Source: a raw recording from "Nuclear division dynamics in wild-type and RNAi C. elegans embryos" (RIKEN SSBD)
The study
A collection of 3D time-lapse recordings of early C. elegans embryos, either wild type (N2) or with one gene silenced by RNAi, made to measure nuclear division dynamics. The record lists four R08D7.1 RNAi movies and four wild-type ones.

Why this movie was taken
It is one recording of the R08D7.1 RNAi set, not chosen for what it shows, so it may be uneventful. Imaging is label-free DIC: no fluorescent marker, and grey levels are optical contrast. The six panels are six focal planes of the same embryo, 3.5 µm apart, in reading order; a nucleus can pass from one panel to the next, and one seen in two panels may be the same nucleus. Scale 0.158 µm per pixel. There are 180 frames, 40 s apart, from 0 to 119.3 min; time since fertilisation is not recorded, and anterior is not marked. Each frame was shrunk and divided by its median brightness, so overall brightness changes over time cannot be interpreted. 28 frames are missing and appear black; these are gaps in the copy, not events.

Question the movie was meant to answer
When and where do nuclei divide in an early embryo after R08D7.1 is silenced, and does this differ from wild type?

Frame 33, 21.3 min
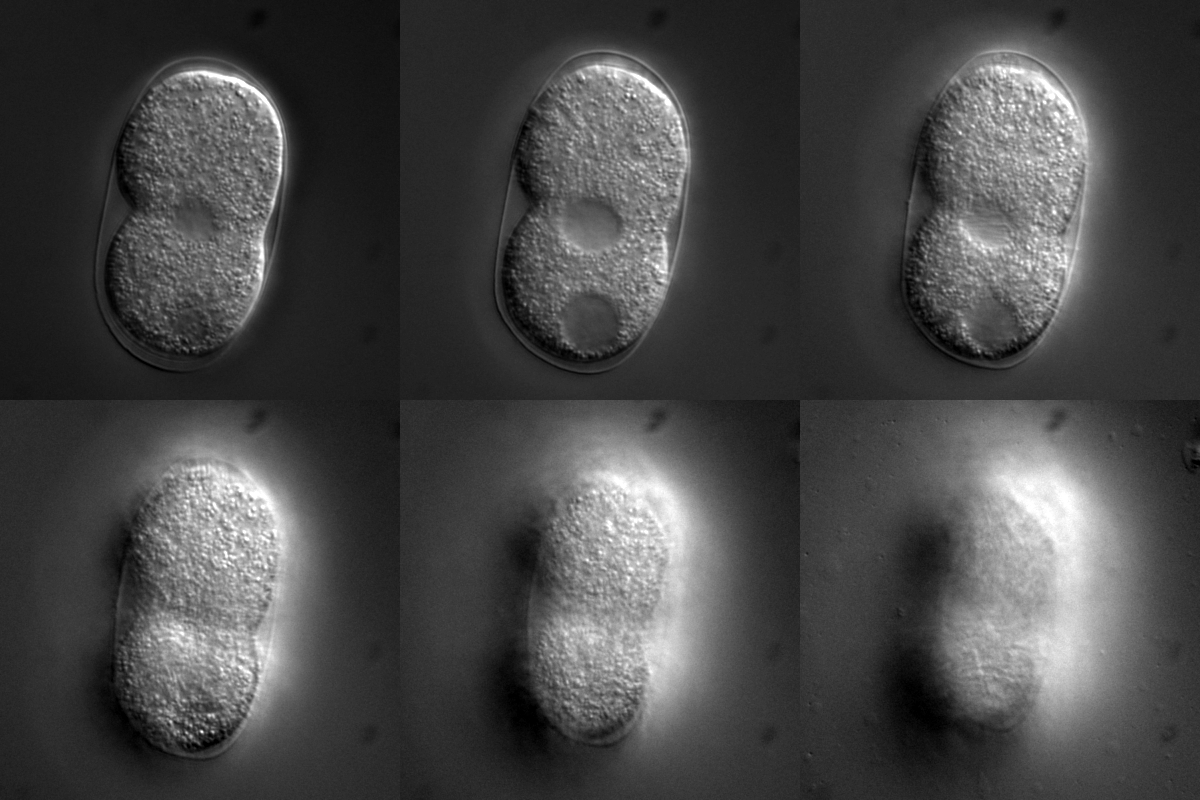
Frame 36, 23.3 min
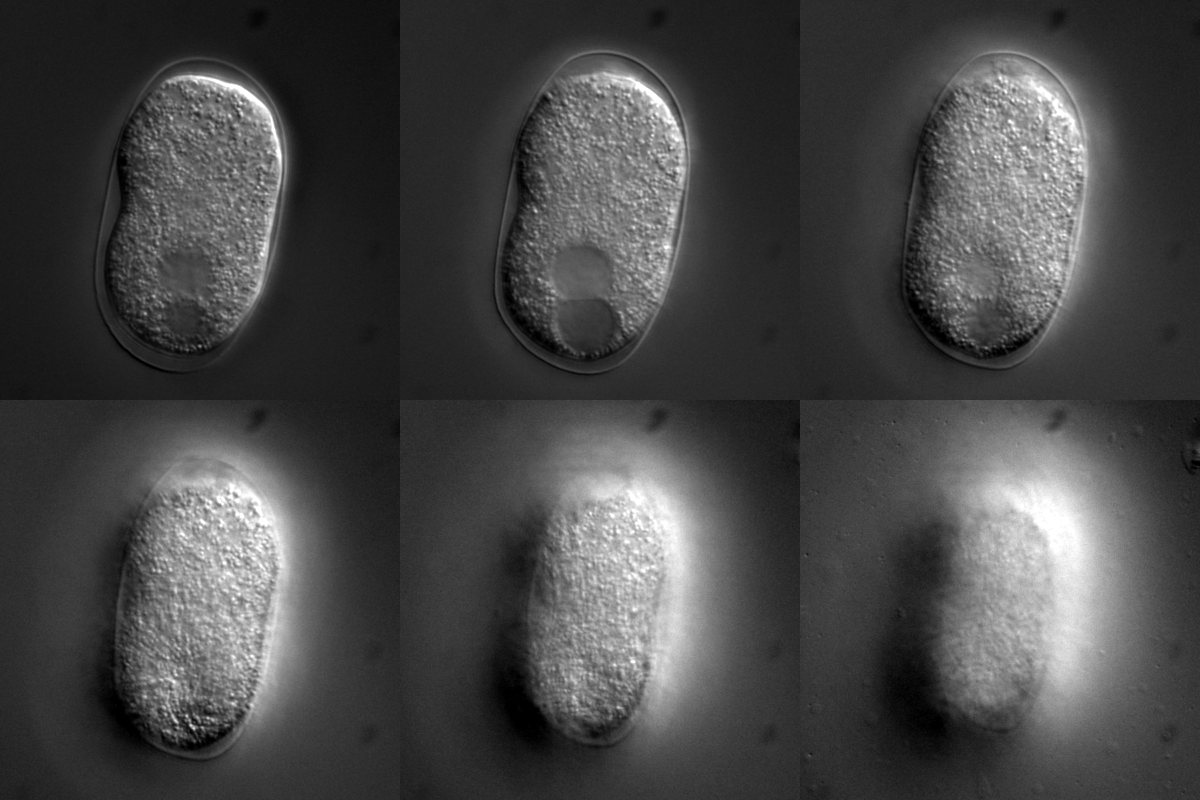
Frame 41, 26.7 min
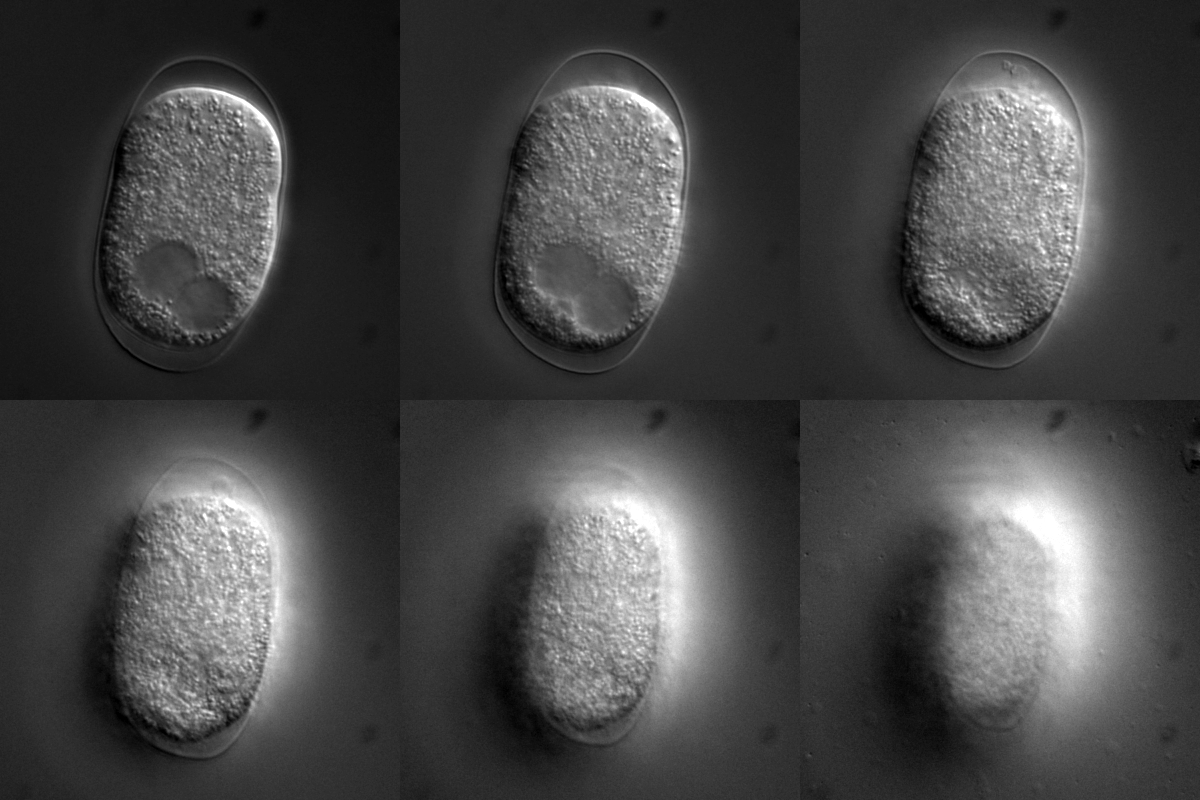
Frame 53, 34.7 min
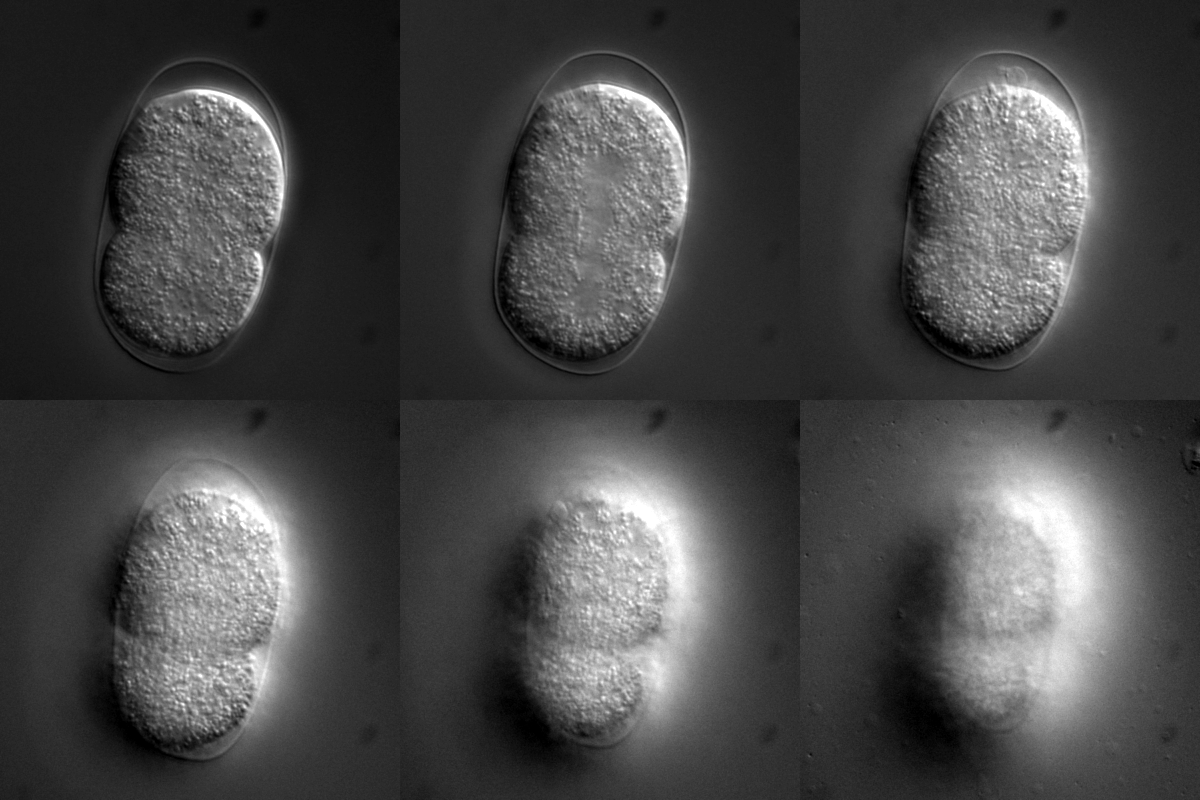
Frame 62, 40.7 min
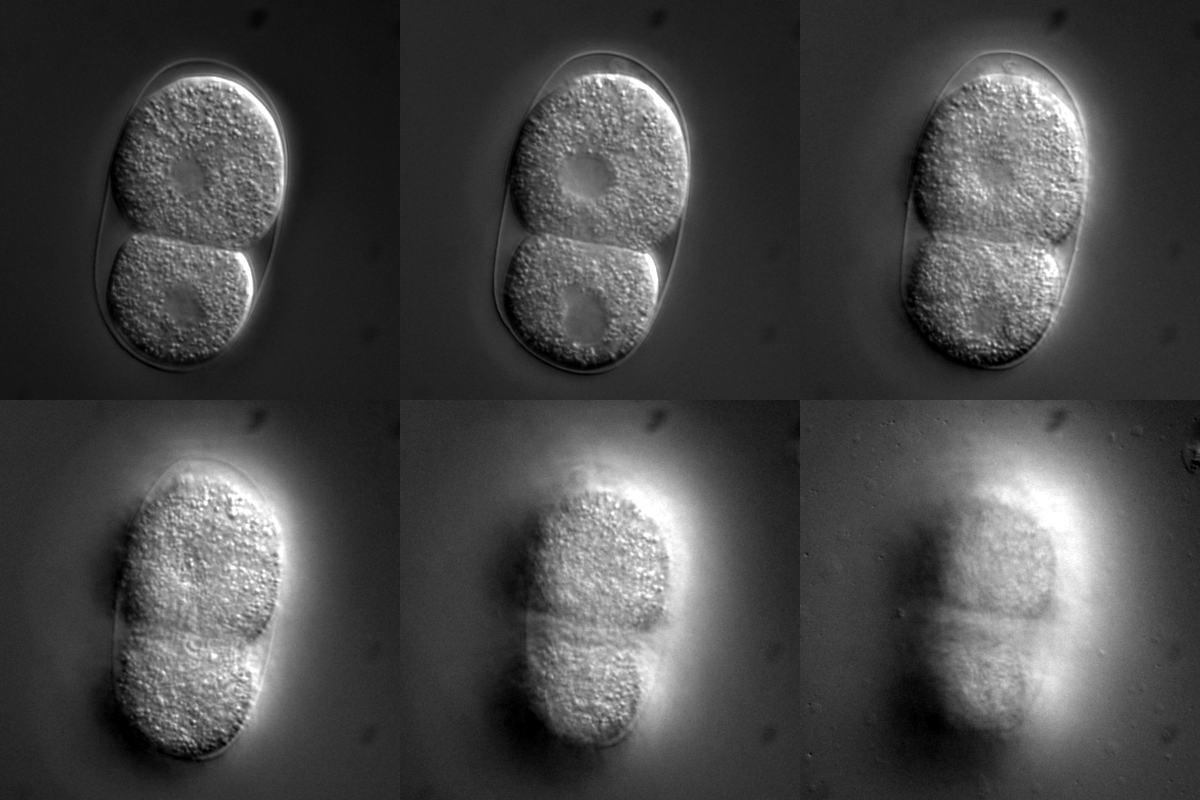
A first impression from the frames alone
Pronuclear envelopes break down before the pair centres. The pronuclei meet at 22.7 min near the posterior end, turn about 45° by 26.7 min and hardly advance. Their outlines fade from about 28 min, and a faint clearing is still posterior at 30.7 min. In the two wild-type and three other R08D7.1 embryos already compared, the pair is near mid-cell before breakdown. Meeting to breakdown takes about 6 min, so centring was weak or late rather than cut short. Reduced cytoplasmic dynein pulling, poor aster growth, or a long pseudocleavage waist that held the pair back could each explain it (inference).

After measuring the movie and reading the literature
Egg and sperm nuclei stuck off-centre
In one of four worm embryos treated to silence R08D7.1, the joined egg and sperm nuclei stayed near the rear end until their envelopes dissolved, whereas in the other three treated embryos and the one normal embryo that could be compared they reached the middle first.

What could not be tested comes first: no microtubule, centrosome, force or temperature was recorded, only one wild-type movie covers this step, and the effect is in 1 of 4 treated embryos. A role for R08D7.1 is therefore not shown.

In a normal worm zygote the egg and sperm pronuclei meet in the posterior half, travel together to mid-cell, turn, and only then lose their envelopes. Published wild type forms its spindle at 52.1 ± 1.5% of egg length.

In this embryo that order is broken. The egg pronucleus meets the sperm pronucleus at 22.0 min at ~76% of cell length, against 69-74% in the three other treated embryos. The pair turns by about 45 degrees (by eye) but makes no net anterior progress. Its outlines fade at 28.0-28.7 min with the clear zone at ~79%, and the zone is still at 77-81% at 30.7-31.3 min. No other plane shows a centred pair. The same measurement puts the three other treated embryos and the one testable wild type at 47-53%. Shrinking, normalisation and missing frames do not produce this.

Between 31.3 and 32.7 min the clear zone comes to span mid-cell. Its anterior edge moves ~13 µm but its posterior edge only ~3 µm, so this is partly spindle or aster extension and the true shift is uncertain. The furrow cuts at ~59%, slightly posterior to ~55% in three other embryos (by eye). One cycle later the P1 nucleus again stays near the posterior cortex until breakdown, while in 4 of 4 other embryos it lies near mid-cell.

The reader's 'weak or late, not cut short' is supported: meeting to breakdown took ~6.3 min, against ~5.3 and ~3.3 min in two timed embryos. A pseudocleavage waist is a poor cause; it relaxes while the pair stays put, and an embryo with a deeper waist centres. Weak dynein pulling, poor aster growth and a generally slow embryo remain open. Against a pure centring defect, the egg pronucleus covered 9.0 µm in its last 80 s against 12.7 µm in a sibling movie, and breakdown to AB breakdown took ~23 min against ~15 in wild type and 17-19 in two treated embryos.

The phenotype class is known: dynactin CAP-Gly mutants centre slowly and assemble the spindle posteriorly, and off-centre nuclei at mitotic onset occur in other nematodes. What is left is one further case, with a late arrival at mid-cell. No paper linking R08D7.1 to centring was found, and the probable source paper could not be read. More embryos with tagged tubulin at a logged temperature would decide.

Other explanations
1. Short or late-growing asters: fits late centring, slow tempo and somewhat slower last leg of egg-pronucleus migration; against, that migration is complete. Not testable in DIC. ~25%.
2. Generally slow or stressed embryo (cooling, dose, handling): P0-to-AB ~1.5x the single WT; compatible with 1 or with weak dynein. Against: 080514_01, same date and also slow, centred. Temperature unlogged; wild type filmed in 2003, RNAi in 2007-08. ~30% as upstream cause.
3. Pseudocleavage waist blocks the pair: relaxed by f38-40 while the pair stays put; 070718_02 has a deeper waist and centres. ~5%.
4. Excess posterior cortical pulling or retention at the posterior cortex: fits P0 and P1; against, the zone moves anteriorly after breakdown, when posterior pulling is normally strongest (established knowledge). ~10%.
5. Premature breakdown: not supported; interval longest of three timed (two others are only lower bounds).
6. Artefact: shrinking and median division do not move positions; missing frame 42 cannot hide a return trip, as f41 and f43 are both posterior. The kymograph's minimum over planes and narrow strip could exaggerate zone length, most at f49-51, where clear areas lie in different planes, but single-plane stills show the posterior pair directly and the same method finds four centred pairs. Excluded for the posterior pair; not for the exact size of the later shift.
7. Rare natural variation: cannot be excluded with one wild type; published wild type 52.1 ± 1.5%, n = 10, makes ~79% unusual.

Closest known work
Nearest: PMC5552355 (opened): dnc-1 CAP-Gly mutants. Same: posterior meeting, poor centring, spindle start in the posterior half. Differs: consistent mutants with tagged centrosomes; spindle stays posterior there. 
PMC13712525 (opened): C. elegans spindle forms at 52.1 ± 1.5% (n = 10); C. inopinata overcentres; NEBD at the centre in 30/34 species. Wild-type norm; opposite defect.
PMC5794175 (opened): N2 spindle central at mitotic onset; many nematode strains have posteriorly or anteriorly off-centred nuclei. Same geometry as a species trait.
PMC13340844 and PMC8956289: search hits only, not opened.
Left as new: only the single R08D7.1-treated case, with late arrival at mid-cell and a posterior P1 nucleus. No paper found linking R08D7.1 to centring. From memory R08D7.1 is the BUD13 splicing-factor homologue, not verified; a check gave no worm embryo phenotype.

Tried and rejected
Automatic cell mask filled the frame, replaced by kymograph and ruler reads. Pseudocleavage block and early breakdown considered and not supported. Looked for another plane with a centred pair: none. WT 030304 could not serve as control. Withdrawn on recheck: an ~8 µm 'jump' of the spindle (partly extension), '67-74%' as meeting positions (the WT 67% is its first frame, after meeting), and 'fast' egg-pronucleus migration. Source paper unavailable.

